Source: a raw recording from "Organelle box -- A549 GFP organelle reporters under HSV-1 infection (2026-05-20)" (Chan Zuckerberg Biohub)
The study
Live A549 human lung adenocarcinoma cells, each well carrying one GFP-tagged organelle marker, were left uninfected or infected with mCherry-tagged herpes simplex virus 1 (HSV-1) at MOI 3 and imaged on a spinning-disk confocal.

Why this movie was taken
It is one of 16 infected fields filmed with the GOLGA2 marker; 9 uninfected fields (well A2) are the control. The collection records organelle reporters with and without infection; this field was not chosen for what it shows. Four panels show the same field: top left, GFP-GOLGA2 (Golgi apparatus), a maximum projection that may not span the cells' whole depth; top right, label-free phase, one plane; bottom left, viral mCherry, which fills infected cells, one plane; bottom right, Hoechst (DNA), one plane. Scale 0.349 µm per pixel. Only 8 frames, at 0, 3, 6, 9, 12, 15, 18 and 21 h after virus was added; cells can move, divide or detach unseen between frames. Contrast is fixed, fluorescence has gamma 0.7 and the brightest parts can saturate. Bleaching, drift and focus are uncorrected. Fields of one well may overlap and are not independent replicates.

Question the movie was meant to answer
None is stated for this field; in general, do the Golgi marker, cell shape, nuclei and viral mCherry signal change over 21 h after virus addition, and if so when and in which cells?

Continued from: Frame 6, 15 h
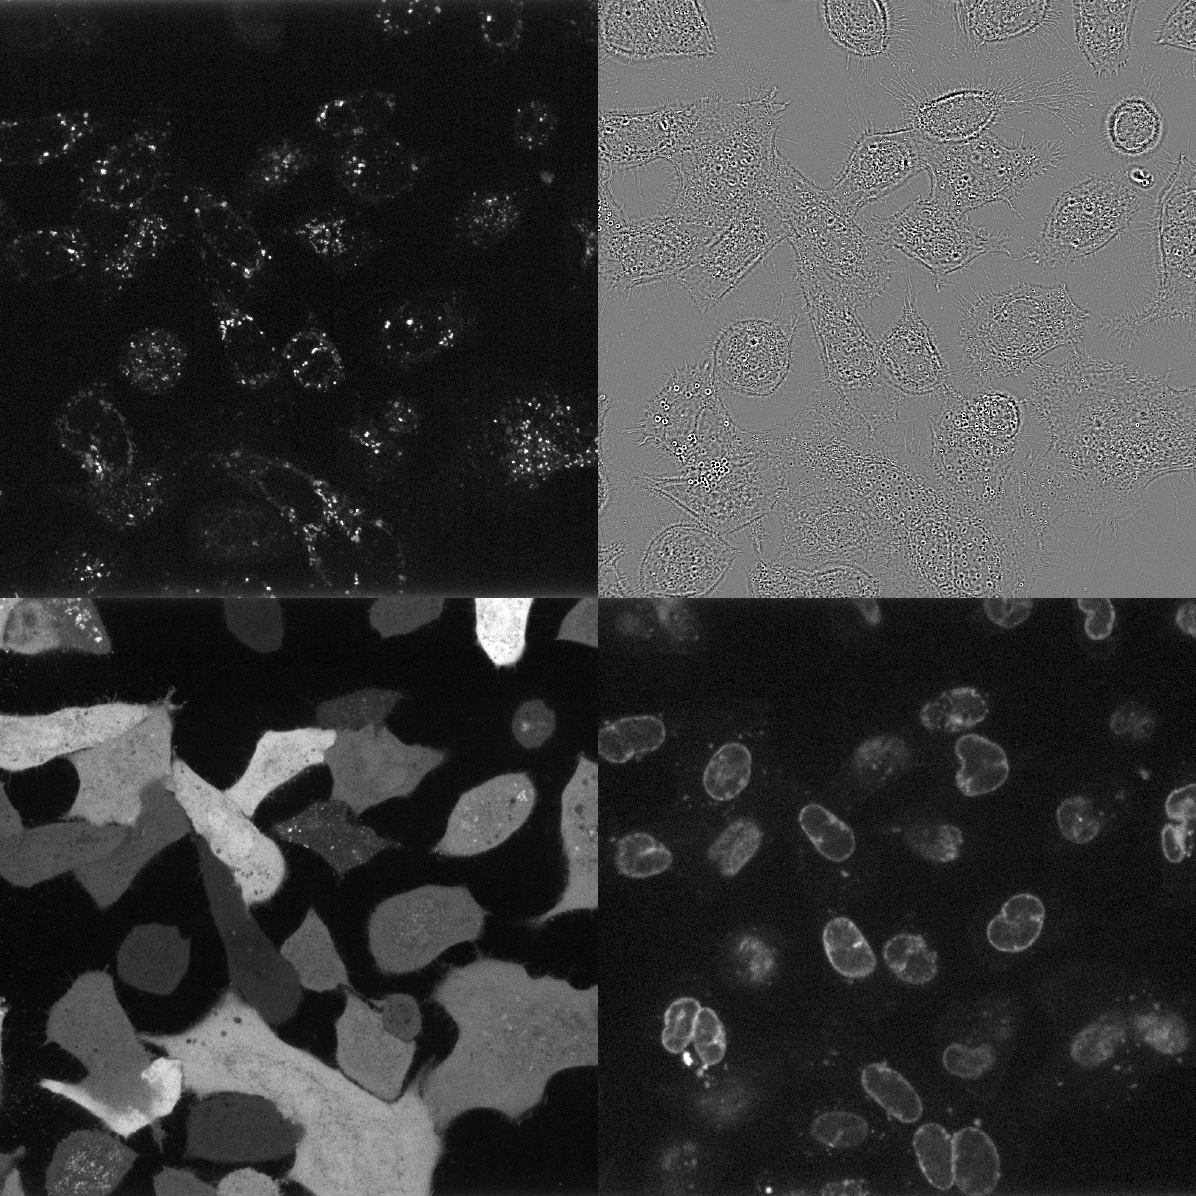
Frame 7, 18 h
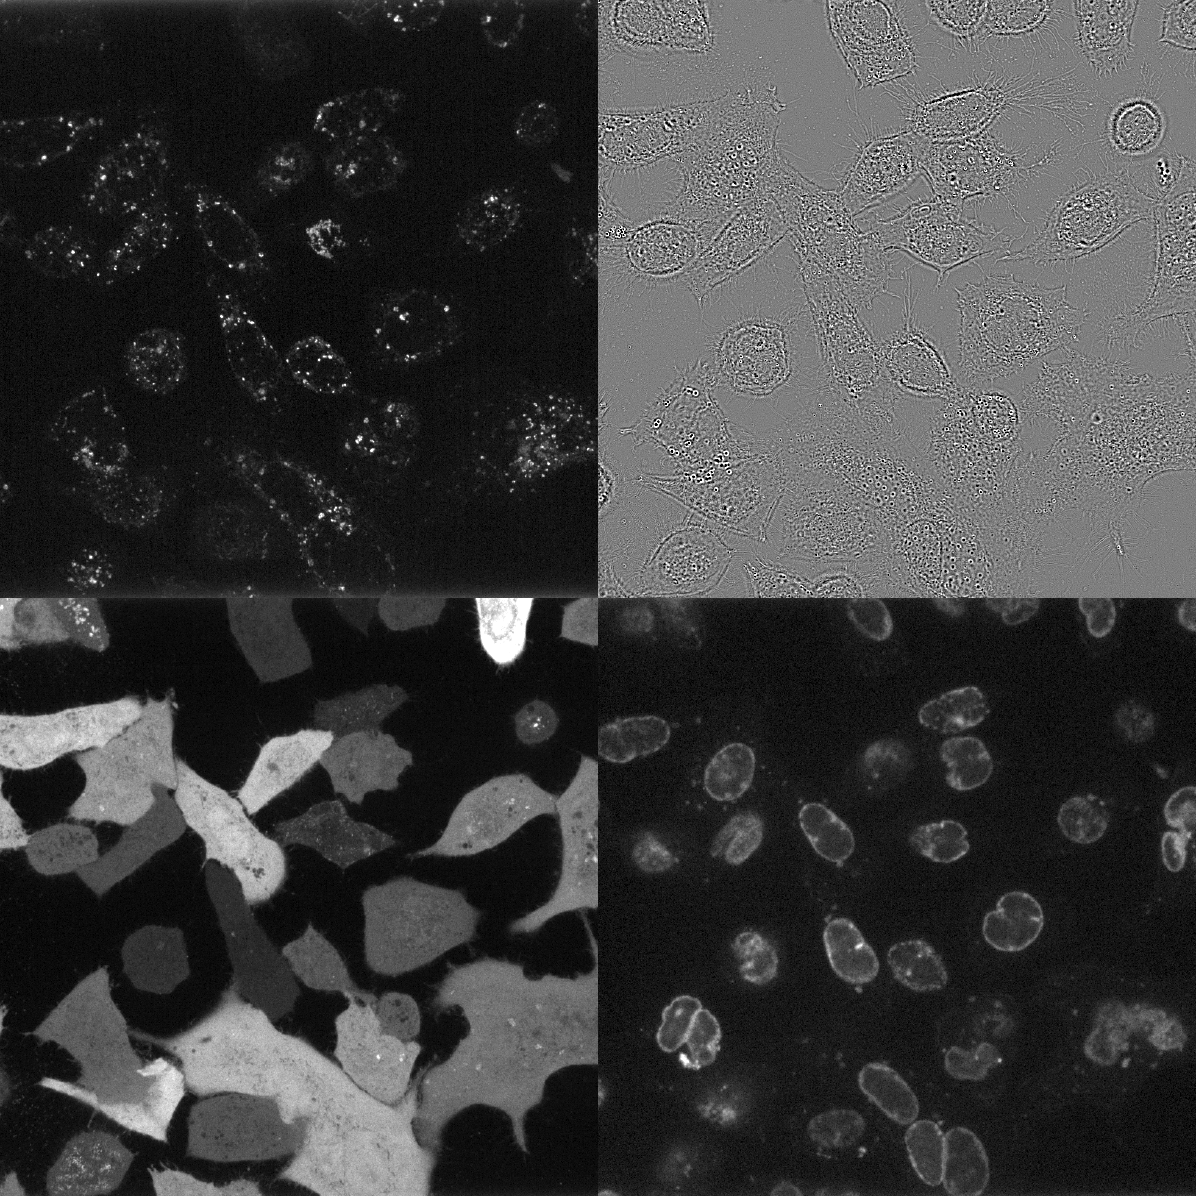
The infection has moved from a general rise in expression into a late phase in which many cells hold their mCherry level and change shape. Late starters are still climbing: the bottom cell has almost doubled and the polygonal cell gained about half, while the large multinucleate bottom cell rose by about a quarter. The very bright top-edge cell is at the display ceiling, so any further rise there cannot be judged. The left-edge cell has pulled in from a broad sheet to a compact oval with mCherry-excluding vacuoles. The right-edge cell, which had been spreading, is withdrawing its lower margin and leaving a trailing tail. Yet the right-hand oval cell has extended a process, so contractility and adhesion remain active.

Golgi fragmentation is mostly advancing: the triangular cell's clumps have broken into smaller puncta around its nucleus, and strands in the large bottom cell look more punctate. The dim, speckled central cell runs the other way, gathering GOLGA2 into a compact mesh. Partial reclustering is possible, but its nucleus is also sharper, so cell height or focus may contribute.

The right-edge cell's two blurred nuclei now meet in one irregular outline, most simply because they overlap in this single plane.

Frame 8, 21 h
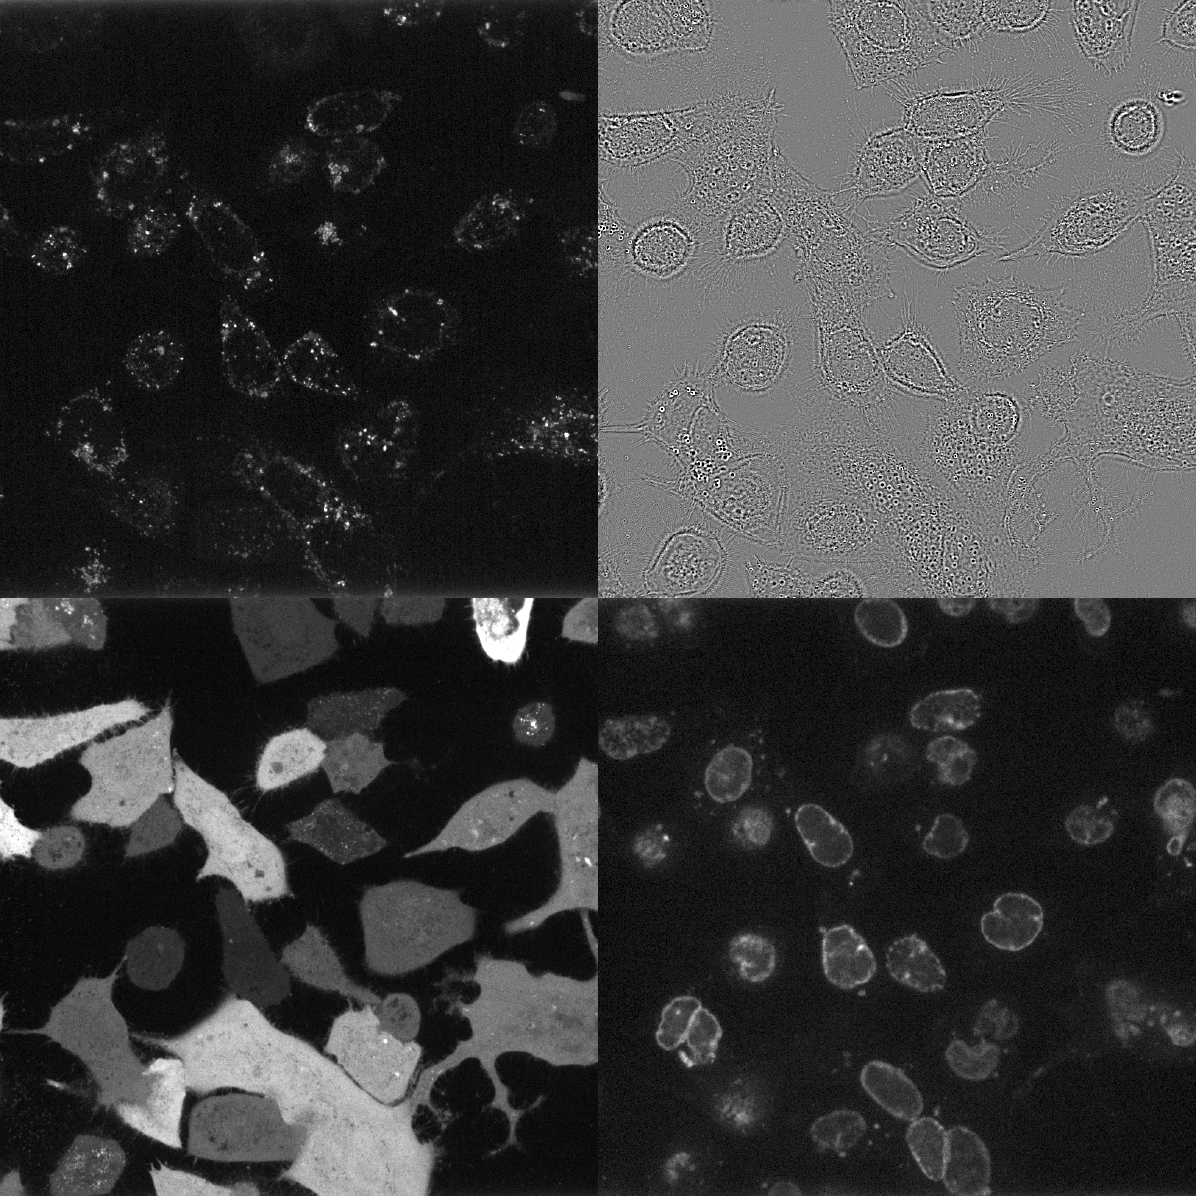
Late infection is now mostly contraction at stable viral expression: mCherry holds roughly steady in most cells while their bodies shrink or detach at the margins. The right-edge cell has withdrawn much of its left and lower border, leaving branched, mCherry-filled strands around open gaps, as expected when contraction outruns release of adhesions. The bright upper-central cell has shortened and rounded, the left-hand oval has become nearly round, and the elongated cell beside it is now a small wedge. Contraction is not universal, since a top-edge cell has broadened. Retained mCherry argues against widespread lysis by 21 h. The very bright top-edge cell now has a large mCherry-excluding pocket inside a bright shell, perhaps a vacuole, so internal damage may be starting there.

GOLGA2 remains scattered in most cells, so the ribbon shows no general recovery. The dim, speckled central cell is an exception, its mesh now a tight clump beside a smaller nucleus; shrinkage may be packing fragments together.

Bright mCherry puncta have multiplied in the round right-hand cell, so such assemblies can build up late as well as early. The right-edge cell's two nuclei lie apart again, dim and out of focus.

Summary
HSV-1 takes over the nucleus for transcription and DNA replication, then, as known from other work, uses host membranes for final envelopment. At 0 h these A549 cells were spread in a sheet, mostly with compact juxtanuclear Golgi. By 3 h, many had contracted before mCherry was detectable, leaving retraction fibres; cell cover fell from about 88% to 74% of the field, and to 62% by 6 h.

By 6 h, mCherry appeared in a subset of cells, some nuclei had Hoechst-poor cavities, probably replication compartments, GOLGA2 clusters were breaking into puncta, and three nuclei at the bottom had come to share one evenly mCherry-filled body. From 9 to 12 h, expression reached nearly every cell and chromatin became restricted to the rim in more nuclei. By 15 h, late expressers were catching up and most remaining Golgi clusters had fragmented, probably through lost ribbon linkage or microtubule anchoring; in other work the viral protein ICP0 dismantles microtubules [PMC2882321].

From 18 to 21 h, mCherry was steady in many cells, though the bottom cell, the polygonal cell and the large multinucleate cell were brighter at 21 h than at 15 h. Many bodies shrank and the right-edge cell withdrew around persistent strands, while a few cells spread. Retained mCherry argues against widespread lysis.

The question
All four features changed. Cell shape changed first, at 3 h across much of the field. mCherry, nuclear cavities and Golgi scattering were evident by 6 h in different subsets of cells; mCherry reached nearly all cells by 12 h, and Golgi scattering most by 15 h. Bright GOLGA2 objects rose from 88 at 0 h to about 285 at 12–15 h.

Three uninfected fields did the opposite: they spread and divided until nearly confluent, nuclei rising from about 27 to 48 per field while this field stayed near 34. They kept compact Golgi and showed no mCherry or nuclear cavities. Infection is therefore the likely cause of the mCherry, nuclear and Golgi changes and of the lasting contraction. The 3 h contraction is less secure as a viral effect, because two other infected fields kept their cover at 3 h.

The order varied between cells, and three-hour gaps hide exact onsets. Each condition is a single well. Single-plane nuclei, focus shifts and bleaching limit comparison of Hoechst and GOLGA2 brightness; uninfected nuclei dim as well.

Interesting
1. The slender central cell stays dim in mCherry through 21 h, yet its nucleus has a chromatin rim and cavities by 9 h. Viral reporter output and nuclear remodelling may be uncoupled, perhaps by genome number or weak late expression. The mismatch is clear; the cause is uncertain. Staining for ICP8, ICP4 and a late protein, plus viral genome FISH, would test it.

2. mCherry puncta overlie the elongated upper cell's nucleus at 6–9 h and largely fade by 12 h, whereas the round right-hand cell keeps some and gains more by 18–21 h. They could be viral assemblies or reporter aggregates. I am moderately sure they are transient in the upper cell, given its sharp nucleus, but not what they are. Fast z-stacks with capsid and replication-compartment markers would help.

3. The large bottom cell has continuous, equal mCherry around three nuclei from 6 h. At 3 h those nuclei lay in cells with visible borders and unequal GOLGA2, and bright GOLGA2 puncta later surround the nucleus of the formerly weak cell. Virus-induced fusion between 3 and 6 h is the best reading; tightly overlapping cells are less likely. Confidence is moderate, because the merging itself was not seen. Membrane labelling, mixed-colour cells and a fusion-blocking gB or gD antibody would distinguish these.

